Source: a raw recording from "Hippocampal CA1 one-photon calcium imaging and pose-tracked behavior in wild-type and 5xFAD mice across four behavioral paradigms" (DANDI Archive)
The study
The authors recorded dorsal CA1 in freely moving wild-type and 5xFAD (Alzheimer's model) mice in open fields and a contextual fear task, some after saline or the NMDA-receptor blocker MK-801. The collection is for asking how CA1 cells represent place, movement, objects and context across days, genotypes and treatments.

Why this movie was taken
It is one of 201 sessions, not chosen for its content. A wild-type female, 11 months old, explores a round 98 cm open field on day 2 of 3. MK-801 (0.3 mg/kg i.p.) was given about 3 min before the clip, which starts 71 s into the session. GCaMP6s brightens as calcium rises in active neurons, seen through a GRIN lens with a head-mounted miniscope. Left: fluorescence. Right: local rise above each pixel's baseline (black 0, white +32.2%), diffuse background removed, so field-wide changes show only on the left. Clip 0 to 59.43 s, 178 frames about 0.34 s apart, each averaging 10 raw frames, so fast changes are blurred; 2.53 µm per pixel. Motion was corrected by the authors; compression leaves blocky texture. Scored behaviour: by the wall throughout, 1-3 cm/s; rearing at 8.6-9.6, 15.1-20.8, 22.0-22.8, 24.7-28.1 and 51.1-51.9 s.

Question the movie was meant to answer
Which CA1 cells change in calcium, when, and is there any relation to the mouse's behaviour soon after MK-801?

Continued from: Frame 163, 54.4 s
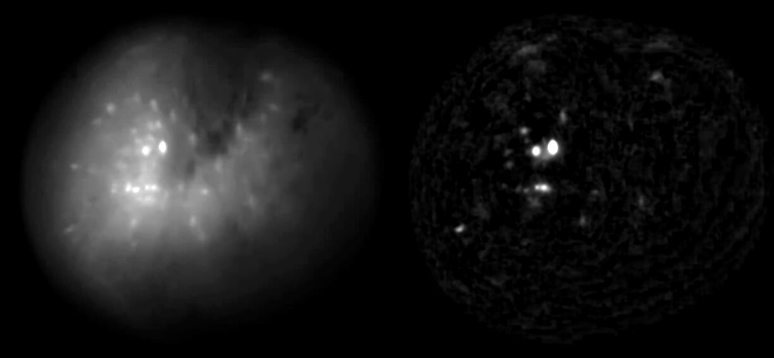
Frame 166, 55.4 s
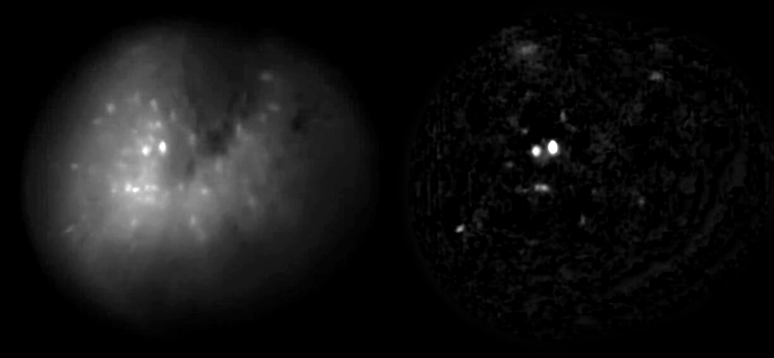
CA1 recruits no clear new neuron over this second, and activity narrows to the two chain cells as the lower pair weakens. The gap-side chain neuron that surged at 53.1 s is still climbing, gaining about a sixth in this second, and the former leader beside it edges upward too. A signal that keeps growing two seconds after its onset points to continued spiking in the gap-side cell, because calcium clearance alone could only lower it; scatter may lend part of the neighbour's gain.

Among the persistently bright cells, both members of the handover pair drop by roughly a third to two-fifths, so the later member's burst was brief, although both remain modestly raised. A small soma beside the chain also sinks close to baseline, a late remnant of the recruitment around the rear. The outer-edge source dims slightly but persists, and the field-wide glow falls by a tenth.

The mouse keeps walking slowly by the wall without rearing, so the same behaviour accompanies both growing and waning cells; it does not by itself explain which cells stay active.

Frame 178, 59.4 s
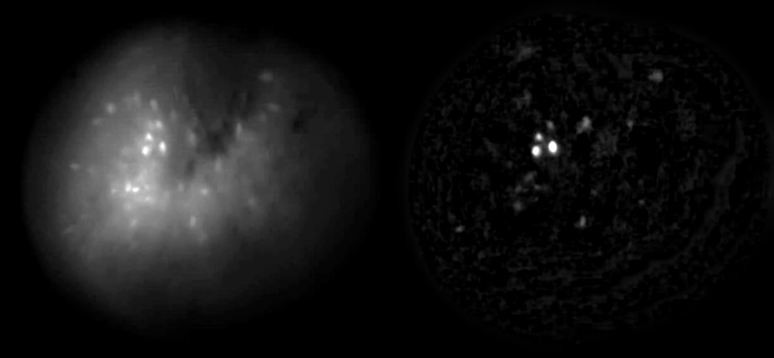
CA1 stays narrowly active for about three seconds, then the chain recruits another neuron while the mouse walks by the wall without rearing. The two chain cells remain bright throughout. The gap-side one, over six seconds after its surge, has lost only about a sixth of its peak, so continued spiking is more likely than slow GCaMP6s decay alone. A soma beside the former leader, silent at 58.1 s, is bright by 58.8 s and clear in raw fluorescence, as expected of a burst. It is the trio's middle position, so a cell active since the start of the clip has probably fired again. The former leader also gains slightly, perhaps from scatter or added spikes. By 59.1-59.4 s, a weaker source beyond the newly active cell and a blurred one near the gap appear, suggesting local excitation or disinhibition.

The lower pair holds a modest, slightly recovering signal until 57.1 s before fading. The outer-edge source also wanes, while the long-lasting cell across the gap persists faintly.

Over the minute, selective turnover continues with and without rearing. Place tuning is untested, and without a matched pre-drug or saline comparison, no MK-801 effect can be assigned.

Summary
Dorsal CA1 neurons, probably mostly pyramidal cells, fire when excitation overcomes local inhibition. Calcium enters with spikes, and GCaMP6s reports it with slow decay; small spike events are easily missed (in cortical imaging, most one- or two-spike events went undetected, PMC8060029). Over this minute a sparse, changing set was active while many somata bright in raw fluorescence showed little rise. A tight trio rose together near 8 s, led in turn from 12.8 s, overlapped at 18.1 s and separated by 19.5 s. At 20.1 s two cells began long transients: the one beside the gap slid away with a half-time near 6 s and was almost gone by 40 s, while the one across it stayed detectable to 59.4 s. Local groups started nearly together at 21.5-22.2, 28.2 and 51.4-52.4 s, then mostly faded within seconds. From 41 s firing concentrated in a chain on the gap's brighter side, whose members led at 42, 46, 48.7 and 53.1 s. Somatic turnover was local, but raw glow swung over the whole field: up about 30% from 17 to 20 s, high until 29 s, and up again by over a quarter from 49.4 to 52.7 s.

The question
Partly answered. Which cells change, and when, is clear for the strongest: the trio (18.1 s), the long-lasting pair (20.1-30.6 s) and the chain (48.0 and 59.4 s). Several steadily bright somata across the gap dimmed slowly while others brightened, probably slow calcium, focus or bleaching changes rather than events. The relation to behaviour is unresolved. Onsets, including small ones, fell within rears about twice as often as when their times were shifted (21 of 57 against about 10), but the strongest showed no clear excess. The trio's 8 s rise and the 21.5 s onset preceded rears, and strong transients also began during walking (32, 35, 42, 46, 48.7, 58.8 s). Rearing is not required, and five rears cannot settle an influence. The glow was not tied to rearing and swung by 20-50% in clips from a saline mouse, this mouse undrugged in another chamber, and other MK-801 mice, so it is not evidence of a drug effect. Place tuning is untested and an MK-801 effect cannot be judged; in mice, brain MK-801 peaked about 30 min after a lower i.p. dose (PMC6806415).

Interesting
1. The same positions fire repeatedly. The trio's middle cell is active at 0, 8, 14, 35, 41, 45 and 58.8 s, and the cell beside the gap at 20, 46 and 53 s, each within about a pixel. High excitability or returning place input could explain this. Same identity is likely; the cause is unknown. Test with cell extraction, position tracking and shuffled event times.

2. One cell across the gap stays raised for about 39 s, in plateaus rather than one smooth decay. Repeated firing, impaired calcium clearance or baseline drift are possible. Confidence is high in persistence, low in cause. Test with spike inference, two-photon imaging and saline sessions.

3. Neighbours start nearly together but stop separately (8, 28-30, 51-54 s). Shared excitation or brief disinhibition may begin firing that each cell's own input then shapes. Confidence is moderate, because scatter inflates synchrony, and two-photon work found neighbouring CA1 place cells no more alike than distant ones (PMC12933062). Test with two-photon imaging plus interneuron recording, and by aligning onsets to many rears in saline and MK-801 sessions.

